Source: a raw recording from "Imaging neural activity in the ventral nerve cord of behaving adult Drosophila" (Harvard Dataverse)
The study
The authors open the dorsal thorax of adult Drosophila and use two-photon microscopy to record nerve cord neurons while the tethered fly moves its legs on an air-supported ball.

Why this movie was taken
It is one whole trial (17 May 2017 by file name, fly 1) of many made to learn when Moonwalker Ascending Neurons (MANs), which project from nerve cord to brain, are active. The line labels a dorsal and a ventral pair. Left: x-z cross-section of the neck connective, 0.104 µm/px horizontally; vertical is depth, scale unknown, spots elongated by the optics. Cyan is GCaMP6s (calcium), red is tdTomato (activity-independent), white is both. Cyan rising relative to red reports calcium; shared changes or shifts suggest tissue motion, which is uncorrected. Spots are not individually identified and may include other axons; fly left/right is unrecorded. Right: simultaneous infrared side view; yellow is a computed tint on pixels that moved. 300 frames, 0.821 s apart, 0-245.4 s; each neural image averages 2 scans, smoothed, at fixed contrast. One camera snapshot per frame, so steps and walking direction are unresolved. No air puff was detected; no control group.

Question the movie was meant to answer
Does calcium in MAN axons change during spontaneous behaviour, and if so, with which movements?

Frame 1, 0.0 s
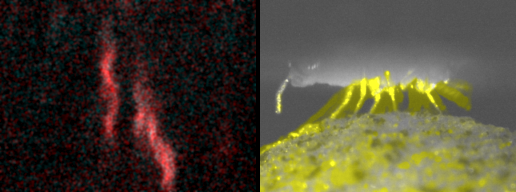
Moonwalker ascending neurons carry signals from the ventral nerve cord, which houses the leg motor circuits, up through the neck connective to the brain. In earlier work, activating neurons in the moonwalker line drove backward walking, and MANs were proposed to contribute by suppressing forward walking. Such axons could report what the legs are doing or help to change it. The trial tests this by watching axonal calcium as the fly behaves spontaneously: spikes open voltage-gated channels, calcium enters and GCaMP6s brightens, while tdTomato tracks only how much axon lies in the imaging plane. GCaMP6s decays slowly, so it reports bouts of firing rather than single steps.

At the start the fly is moving: several legs and much of the ball surface carry the motion tint, though one snapshot cannot show stepping or direction. Despite this, the two main axon profiles are dominated by tdTomato, with only a faint GCaMP contribution, slightly stronger in the upper part of one. Calcium therefore appears low, arguing that leg movement alone need not strongly activate these axons, although one frame sets no baseline. Their wavy outlines probably reflect tissue moving during the depth scan. Which profiles belong to the dorsal or ventral pair is unknown.

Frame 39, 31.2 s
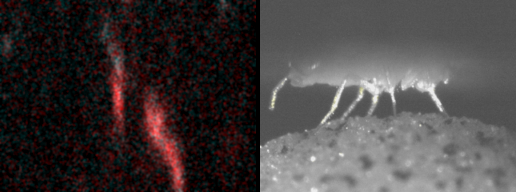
The fly has stopped moving and stands with its legs planted on the ball. It had paused once before: legs and ball moved through 15.6 s, stopped at 16.4-17.2 s, were fully active again by 18.9 s and stopped once more from 27.1 s. With the legs quiet, the axon profiles are straighter and smoother. This supports the earlier reading that their waviness came from leg and body forces shifting the nerve cord during the depth scan.

Stopping brings no calcium rise: tdTomato still dominates both axons, and GCaMP6s remains relatively stronger only in the upper part of one. Instead, the MAN axons probably had two modest, shared rises during movement. GCaMP6s relative to tdTomato about doubled by 3.3 s and was nearly back by 5.7 s. At 19.7 s, within about a second of movement resuming, it more than doubled again in both still-recognisable profiles, then faded by 23.0 s. The profiles dim and break up at 20.5 s, but the rise came first, and its decay over about three seconds fits GCaMP6s better than displacement. Calcium stayed low through the long movement from 5.7 to 15.6 s, so sustained movement alone seems a poor driver of these axons.

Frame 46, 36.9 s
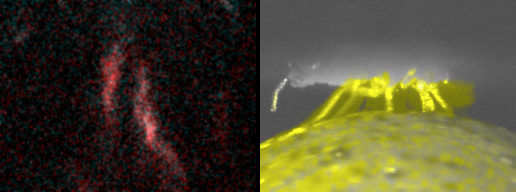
The MAN axons probably had a brief, shared calcium rise as the fly switched from general movement to a hind-leg reach. Leg motion returned at 32.0 s and the ball was moving strongly by 32.8 s with calcium low. By 33.6 s the ball was nearly still, the front and middle legs were planted and the hind legs reached behind the body; in that one sample GCaMP6s relative to tdTomato doubled in both main profiles. It then fell steadily to near its quiet level by 36.9 s.

The posture resembles hind-leg grooming, though contact cannot be resolved. The profiles also shortened and shifted shallower, and fainter GCaMP-rich spots appeared deeper, so the reach deformed the neck connective and may have brought other axons, or other parts of these, into the plane. However, the legs stayed extended through 35.3 s while the signal was already fading with a half-time of about a second, so the decay follows GCaMP6s kinetics better than posture. By 36.1 s the hind legs were back near the ball, and general movement was strong at 36.9 s without a new rise, again arguing against a simple link with leg motion.

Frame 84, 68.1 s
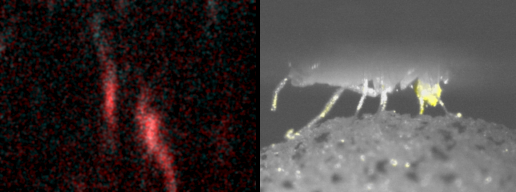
The MAN axons probably underwent a strong, repeated calcium rise in the middle of this bout of movement. GCaMP6s begins to rise at 40.2 s and by 41.0 s outshines tdTomato in both main profiles, about three to four times the quiet ratio. It falls to about half its peak by 46.0 s, then climbs again at 46.8 s and at 50.1-50.9 s before tdTomato regains dominance by 54-55 s. These renewed rises show that firing recurred; a single burst could not leave such a signal.

The profiles split and spread at 41.9 s, so displaced tissue alters their shapes. However, the raised ratio is clear at 41.0, 43.5 and 46.8 s in recognisable profiles, which favours real calcium and makes the earlier weaker rises more plausible too.

Legs and ball move throughout the bout, including its late, low-calcium part, so general movement cannot be the trigger. The fly stops for a sample at 56.6 s, moves again at 57.4 s, and a small rise follows at 59.1 s. It stands from 62.4 s. A further burst of movement at 65.7-66.5 s brings no rise at all, and by 68.1 s motion centres on the hind legs, possibly grooming.

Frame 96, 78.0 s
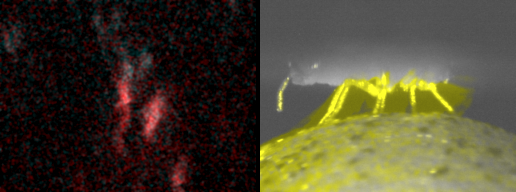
The fly spends most of this interval in what is probably hind-leg grooming, and the MAN axons stay quiet. The front and middle legs stay planted on a still ball while the hind legs move from beneath the abdomen to extend together behind it at 69.8 and 71.4 s, then return by 74.7 s. In flies, grooming alternates sweeps of a body part with rubbing of the legs (PMC4136539), though contact is unresolved here.

The reach reversibly deforms the connective: both axon profiles move shallower and their tdTomato dims, then they recover as the legs return. One looks slightly GCaMP-richer at 69.8 s, but across both axons the balance of GCaMP6s to tdTomato hardly changes through the whole reach. Displacement of this kind therefore shifts the axons without imitating a calcium rise. The doubling during the similar reach at 33.6-34.5 s is more likely to have been real calcium, and the reach itself is not enough to produce one.

General movement resumes by 76.3 s and is strong at 78.0 s. The main profiles bend and break up but remain tdTomato-dominated. GCaMP is mainly evident in faint shallower patches, possibly other axons, so movement onset brings no clear MAN response yet.

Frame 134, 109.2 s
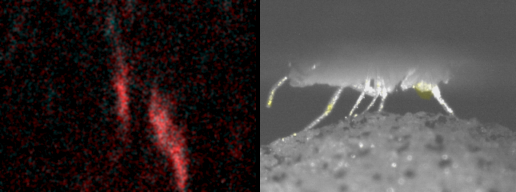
The MAN axons probably had one clear, shared calcium rise as a movement bout ended, and a smaller one in the next bout. GCaMP6s climbs from 82.1 s and peaks at 83.7 s, when it matches or exceeds tdTomato along much of both recognisable profiles, most strongly in the right-hand one. At 83.7 s the ball is moving less, and from 84.5 to 86.2 s the fly stands. The signal decays during this pause in straight, smooth axons with a half-time of about a second, as GCaMP6s does after firing stops, so tissue shift explains it poorly. The rise began before the stop, so standing did not trigger it, but the axons may have fired while movement slowed or changed.

Movement resumes at 87.0 s and runs to 100.9 s, mostly with low calcium. A weaker rise at 91.9-92.7 s, mainly in the right-hand profile, fades by about 95 s.

From 102.6 s the fly stands, and both axons become smooth and tdTomato-dominated. At 109.2 s only slight motion remains, mainly beneath the rear body, yet the right-hand profile extends deeper, so the connective can shift even without walking.

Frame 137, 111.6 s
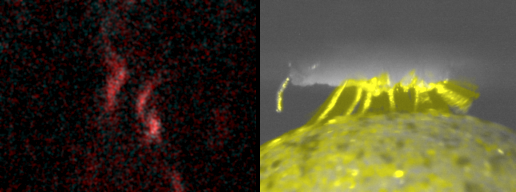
The fly goes from standing to vigorous leg movement within one sample, and the MAN axons show no clear calcium response. At 109.2 s the legs are still planted, with slight motion beneath the rear body. By 110.0 s all visible legs and the ball are moving, and they continue to do so through 111.6 s. GCaMP6s normally brightens within a few hundred milliseconds of a strong spike burst, so a large burst at onset should have appeared by now. Instead, tdTomato dominates both profiles, with only slight GCaMP-richer patches in the bend of the right-hand one at 110.8 and 111.6 s.

The connective deforms as the legs engage: the left-hand profile dims, then shortens and tilts, while the right-hand one kinks and is broken by 111.6 s. This fits movement forces displacing the axons during the depth scan, and it could hide a weak calcium change. With the earlier onset at 78.0 s, it argues that starting to move is not sufficient to drive MANs strongly.

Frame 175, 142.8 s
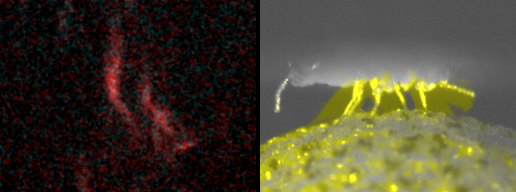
The MAN axons probably had several modest, shared calcium rises here rather than one. GCaMP6s relative to tdTomato more than doubles at 113.3 s, stays raised through 116.5 s in recognisable profiles and is back near its quiet level by 120.6 s. It rises again from 122.3 s and peaks at 125.6 s, when both profiles are smooth, straight and pale and the ball has slowed. It then fades by 129.7 s. The two axons rise and fall together; the right-hand one is somewhat GCaMP-richer throughout, which need not mean that it fires differently.

Legs and ball move from 110.0 s to 128.0 s, then nearly stop at 128.8-129.7 s before resuming, and much of this movement passes with low calcium. The first rise comes with the ball turning and the second with it slowed, so ball speed does not explain both.

A third, weaker rise begins at 133.8 s and is still present at 136.2 s, when the ball stops and the hind legs reach backward, probably grooming. Both axons shift shallower and faint spots appear deeper, which may contribute, but the ratio falls steadily by 139.5 s. Movement resumes at 140.3 s and tdTomato still dominates at 142.8 s.

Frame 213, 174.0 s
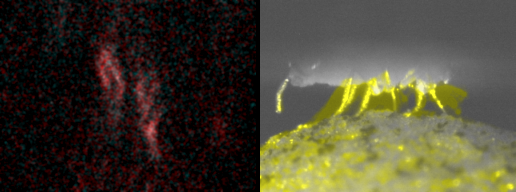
The MAN axons probably had one of the trial's strongest shared calcium rises here, sustained for several seconds of movement. The fly resumes moving at 160.9 s with both profiles tdTomato-dominated through 163.3 s. GCaMP6s then climbs from 164.1 s, exceeds tdTomato by 165.8 s at about four times the quiet ratio, and remains high through 169.1 s. It drops by half between 168.2 and 170.7 s and has largely faded by 174.0 s although movement continues. A plateau of this length implies continued or repeated firing, and its start more than three seconds into the bout again separates it from movement onset.

Body forces distort the connective around the peak, breaking the right-hand profile. But the left-hand one is still split into two strands at 174.0 s, now with tdTomato dominant, so displacement alone is a poor explanation for the rise.

The ball is heavily streaked at 169.1 s, suggesting fast rotation, so these axons need not fire during slowing. MANs may follow particular vigorous actions, perhaps including backward walking, but direction is unresolved.

Earlier, a weaker rise at 145.3 s in dim, broken profiles faded as the fly stopped. From 148.5 to 159.2 s only the hind end was active, probably grooming; both axons stayed tdTomato-dominated despite lying shallower, with faint GCaMP-richer spots deeper.

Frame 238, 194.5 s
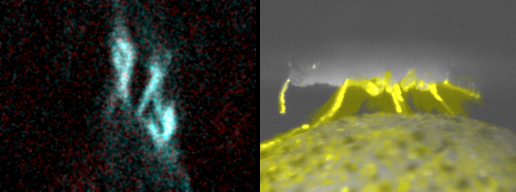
The MAN axons probably had two strong, shared calcium rises here, each starting within about a second of movement resuming. The fly halts at 183.0 s and is moving again at 183.8 s with tdTomato dominant; at 184.7 s GCaMP6s has more than tripled relative to tdTomato, and it peaks at 185.5-186.3 s while legs and ball move. The fly then stands from 187.1 to 191.2 s with planted legs and a still ball, and the signal decays in straight, smooth profiles with a half-time of about a second. So the raised signal at 187.9 s is the remnant of firing during movement, not a response to standing. Its decline in an undisturbed connective is the cleanest evidence yet that such signals are real calcium.

Movement returns at 192.0 s, GCaMP6s is rising at 192.9 s, and by 193.7-194.5 s it dominates both profiles, the trial's brightest so far. The left-hand one remains recognisable while its neighbour bends and splits, so motion alters the shapes, but strong firing is the likeliest cause of the brightening.

Movement from 174.0 to 182.2 s, with short lulls, brought little calcium, so moving is not enough. MANs may follow particular actions or transitions, whose direction remains unresolved.

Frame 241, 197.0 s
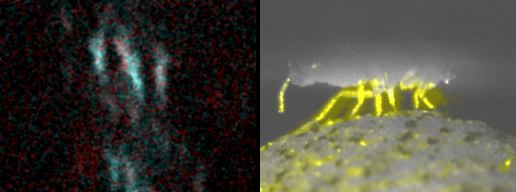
The MAN axons are probably coming down from their calcium peak: strong firing has likely dropped, and GCaMP6s decays over a couple of seconds. At 195.3 s GCaMP6s is still bright, especially in the deeper part of the right-hand axon. By 196.2 s both profiles are paler as GCaMP6s falls toward tdTomato, with the left-hand one fading sooner. GCaMP6s still exceeds tdTomato, about four times the quiet ratio, so calcium remains high.

The fall does not continue at 197.0 s. Both markers are dim there, the profiles lie shallower and in three pieces, and faint GCaMP-richer spots appear deeper, so axon has probably left the plane; but the ratio of GCaMP6s to tdTomato is no lower than at 196.2 s. The dimming is therefore mostly displacement, and firing may not have stopped. The third piece could be another axon, or one of the two caught in a second position by the averaged scans.

All visible legs keep moving, but ball texture is sharper at 197.0 s, suggesting slower rotation. Calcium was highest before this apparent slowing, so slowing probably did not trigger the rise.

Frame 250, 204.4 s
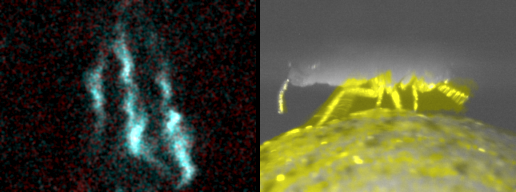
The MAN axons probably fire in at least two further episodes, so calcium rises repeatedly within one movement bout. At 197.8 s GCaMP6s is intensely bright in both main profiles, at the highest ratio to tdTomato in the trial so far, and it is still bright at 198.6 s. It fades through 200.3 s and is close to balanced with tdTomato at 201.9 s. By 203.5 s it dominates both again. A fall over about four seconds and a rise within 1.6 s fit GCaMP6s.

The connective is badly distorted at 201.9 s, which may exaggerate that trough. But at 197.8, 198.6 and 203.5 s both profiles are recognisable and GCaMP-rich, favouring real calcium. By 204.4 s the signal spans several long, wavy pieces reaching deeper, so displaced or additional axons may contribute.

Legs and ball move throughout, though ball motion is weaker at 197.8 s, when the hind legs extend behind the body. The ball is smeared both at the trough and at 204.4 s, but sharper at 198.6 s, so apparent ball speed does not predict calcium. A hind leg also extends behind the body at 199.4 and 204.4 s, but similar postures earlier occurred without a rise.

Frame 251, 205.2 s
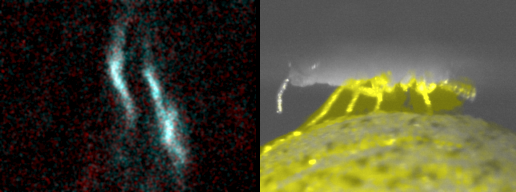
The MAN axons probably still hold high calcium from the latest firing episode, now perhaps just past its peak. The connective has settled enough for both main profiles to reappear as continuous, slanting strands, and GCaMP6s still exceeds tdTomato along much of each. The rise therefore persists when the distortion lessens, favouring real calcium over displacement. Both axons look somewhat paler than at 204.4 s, especially the deeper part of the left-hand one. Slow GCaMP6s decay could explain this, but so could a changed imaging plane, and one sample cannot show that firing has stopped.

The additional pieces at 204.4 s have largely vanished within 0.8 s. Because each image averages two scans, they were probably mostly the same two axons caught in different positions, making my earlier suggestion of additional axons less likely.

The legs keep moving and the ball is still streaked, so it is probably rotating fast. Nothing visible in the behaviour marks the small fall in calcium.

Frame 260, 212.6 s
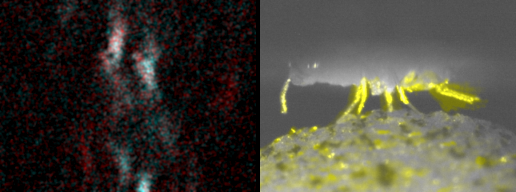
The MAN axons probably keep firing for about two more seconds, then fall quiet as the fly briefly stops. GCaMP6s levels off rather than falling further, staying well above tdTomato at 206.8 s and bright in part of the right-hand profile at 207.6 s, so firing continued after the peak at 204.4 s. Both axons fade by 208.5-209.3 s while the legs still move, and tdTomato prevails by 210.1 s, when the fly stands on a nearly still ball. Firing therefore probably dropped before the stop, and the stop did not trigger a rise.

At 211.7 s legs and ball move vigorously, yet both distorted axons are strongly tdTomato-dominated.

By 212.6 s a hind leg extends behind the body, ball motion is weaker, and GCaMP6s relative to tdTomato has doubled in both axons, most visibly in the right-hand one. The axons have shifted shallower and GCaMP-rich spots appear deeper, as in earlier reaches. But the grooming reaches at 69.8 and 153.5 s displaced the axons in a similar way without such a change, so this is probably a new calcium rise, starting within about a second of resumed movement.

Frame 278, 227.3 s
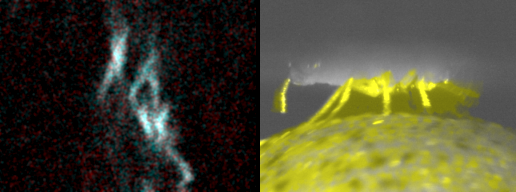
The MAN axons probably fire in a brief burst and then, after a quieter stretch, strongly again by the end of this interval. The signal that began at 212.6 s peaks at 213.4 s, when GCaMP6s exceeds tdTomato in both axons. The fly then stops with its hind legs extended, and the markers are nearly balanced at 215.0 s and tdTomato-dominated by 216.7 s. Both profiles lie shallower with extra spots beside them, but the steady decay, with a half-time of about a second while the reach continues, points to real calcium.

Movement at 217.5-219.1 s brings only a small rise, and calcium returns almost to its quiet level while the fly mostly stands at 219.9-222.4 s. Movement resumes at 223.2 s with another small rise at 224.1 s. GCaMP6s then climbs further, at 225.7 s on a nearly still ball with a hind leg raised, and by 227.3 s it outshines tdTomato along both axons. Comparable leg motion thus accompanies weak and strong signals, so these axons seem to follow something more specific, such as a particular action; backward walking remains possible but untested here.

The right-hand axon's looped outline is probably one axon caught in two positions by the averaged scans.

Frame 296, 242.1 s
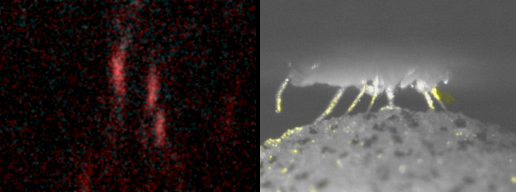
The MAN axons probably stop firing strongly partway through this movement bout, and their calcium returns near its quiet level before the fly stands. GCaMP6s exceeds tdTomato in both profiles from 227.3 to 231.4 s and, more weakly, at 232.3 s. By 234.7 s tdTomato is regaining dominance, which is clear in both at 237.2 s. A raised signal lasting at least five seconds suggests continued or repeated firing, and the parallel fall fits shared drive to the two axons.

Legs and ball keep moving through 241.3 s, with a lull at 238.0 s, and the ball is heavily streaked at 239.7 s yet GCaMP6s stays low. Neither ongoing movement nor apparent ball speed therefore explains the activity. The strands bridging the profiles at 232.3 and 234.7 s are probably axons displaced during scanning.

By 242.1 s the fly stands, with slight hind-end motion, and both axons are smooth and tdTomato-dominated. Here calcium was already low when the fly stopped and standing brings no rise, whereas at 187.1 s the fly stopped soon after a peak and the signal was still decaying.

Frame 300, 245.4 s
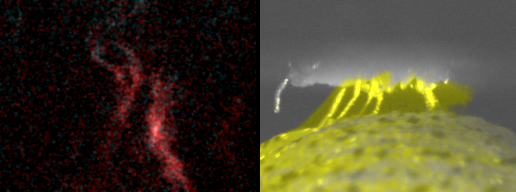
The MAN axons stay quiet as the fly goes from standing to vigorous movement, so the trial ends with another onset that brings no clear calcium rise. Through 243.8 s the front and middle legs stay planted on a still ball and only the hind end moves. By 244.6 s all visible legs and the ball are moving, and this continues at 245.4 s, yet tdTomato dominates both axons throughout. A large burst at onset should have begun to brighten GCaMP6s by then, though a later rise, like some earlier ones, would fall beyond the recording.

Movement forces again deform the connective: the right-hand profile spreads, then the left-hand one forks, probably one axon caught in two positions. Its paler shallow ends are weak evidence for calcium.

Across the trial, MAN calcium rises in both axons almost only while the fly moves, six times within about a second of movement resuming, yet most restarts and much ongoing movement bring no rise. In other recordings MANs were most active during pushing on the ball and backward walking, and more weakly during forward walking (PMC10076225). Such specific actions remain plausible here, but one uncontrolled trial with unresolved direction cannot identify them.

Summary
Moonwalker ascending neurons carry signals from the nerve cord, which houses the leg motor circuits, through the neck connective to the brain. Spiking admits calcium and brightens GCaMP6s, while tdTomato reports how much axon lies in the plane. The fly alternated between movement bouts, standing and probable hind-leg grooming. At 0.0 s it moved while tdTomato dominated both main axon profiles, as in most later samples. GCaMP6s rose modestly in both at 3.3, 19.7 and 33.6 s, strongly at 41.0 s with renewed rises to 50.9 s, then more moderately at 83.7, 113.3-116.5, 125.6 and 136.2 s. It was high again from 165.8 to 169.1 s, fading by 174.0 s despite continued movement. Two strong rises followed restarts of movement, peaking at 185.5-186.3 s and from 193.7 s, with repeated firing to 207.6 s and the trial's highest ratio at 197.8 s. Further rises came at 213.4 s and 227.3-232.3 s. Both axons were quiet by 242.1 s and at the final movement onset. The connective shifted and deformed throughout, so rises in recognisable profiles, as at 205.2 s, are the most trustworthy.

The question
The movie answers partly. Calcium in these axons very probably changes during spontaneous behaviour: GCaMP6s dominates both continuous profiles at 205.2 s. After peaks at 83.7 and 186.3 s it also decays with a half-time of about a second in straight axons while the fly stands, which displacement explains poorly. Grooming reaches at 69.8 and 153.5 s moved the axons without raising the ratio. Movement is the usual setting: nearly all increases occurred while the fly moved, more often than its share of moving time predicts. It is not sufficient: leg and ball motion at 0.0, 78.0, 174.0 and 245.4 s occurred with tdTomato dominant, and only about a third of restarts brought a clear rise within a second. Apparent ball speed did not predict rises. Three other trials of this dataset, two from other flies, also show increases mostly during movement. Which movement matters is unresolved. In other recordings MANs were linked prominently to pushing on the ball and backward walking (PMC10076225), which this movie can neither support nor exclude. One trial with uncorrected motion and unidentified axons cannot settle the link.

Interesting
First, calcium was raised far more often late in the trial: in about 60% of samples after 180 s but only about a fifth before, although the fly moved for a similar share of the time. Rises also followed restarts more promptly then, as at 184.7 and 192.9 s. The quiet ratio returned to its early level at the end, so bleaching is not the cause. MANs might follow particular actions, accumulated drive or a changing internal state. I am confident of the pattern in this trial, not of its generality. Fast video with ball tracking, aligned to rises over many trials and flies, would test this.

Second, the two axons rose and fell together throughout, including at 125.6 s; the right-hand one was slightly GCaMP-richer almost all the time, which more likely reflects expression or imaging depth than separate firing. They probably share input. Confidence in shared rises is high, but distorted profiles may blend the two. Motion-corrected cross-sections with identified dorsal and ventral axons would test it.

Third, probable grooming repeatedly moved the axons shallower and reversibly, as at 69.8-74.7 s. Abdominal or thoracic forces may strain the connective, perhaps engaging stretch-sensitive neurons. I am confident of the shift, but sensory consequences are a guess. Moving the hind legs passively while imaging tdTomato and mechanosensory axons would separate mechanical from neural effects.

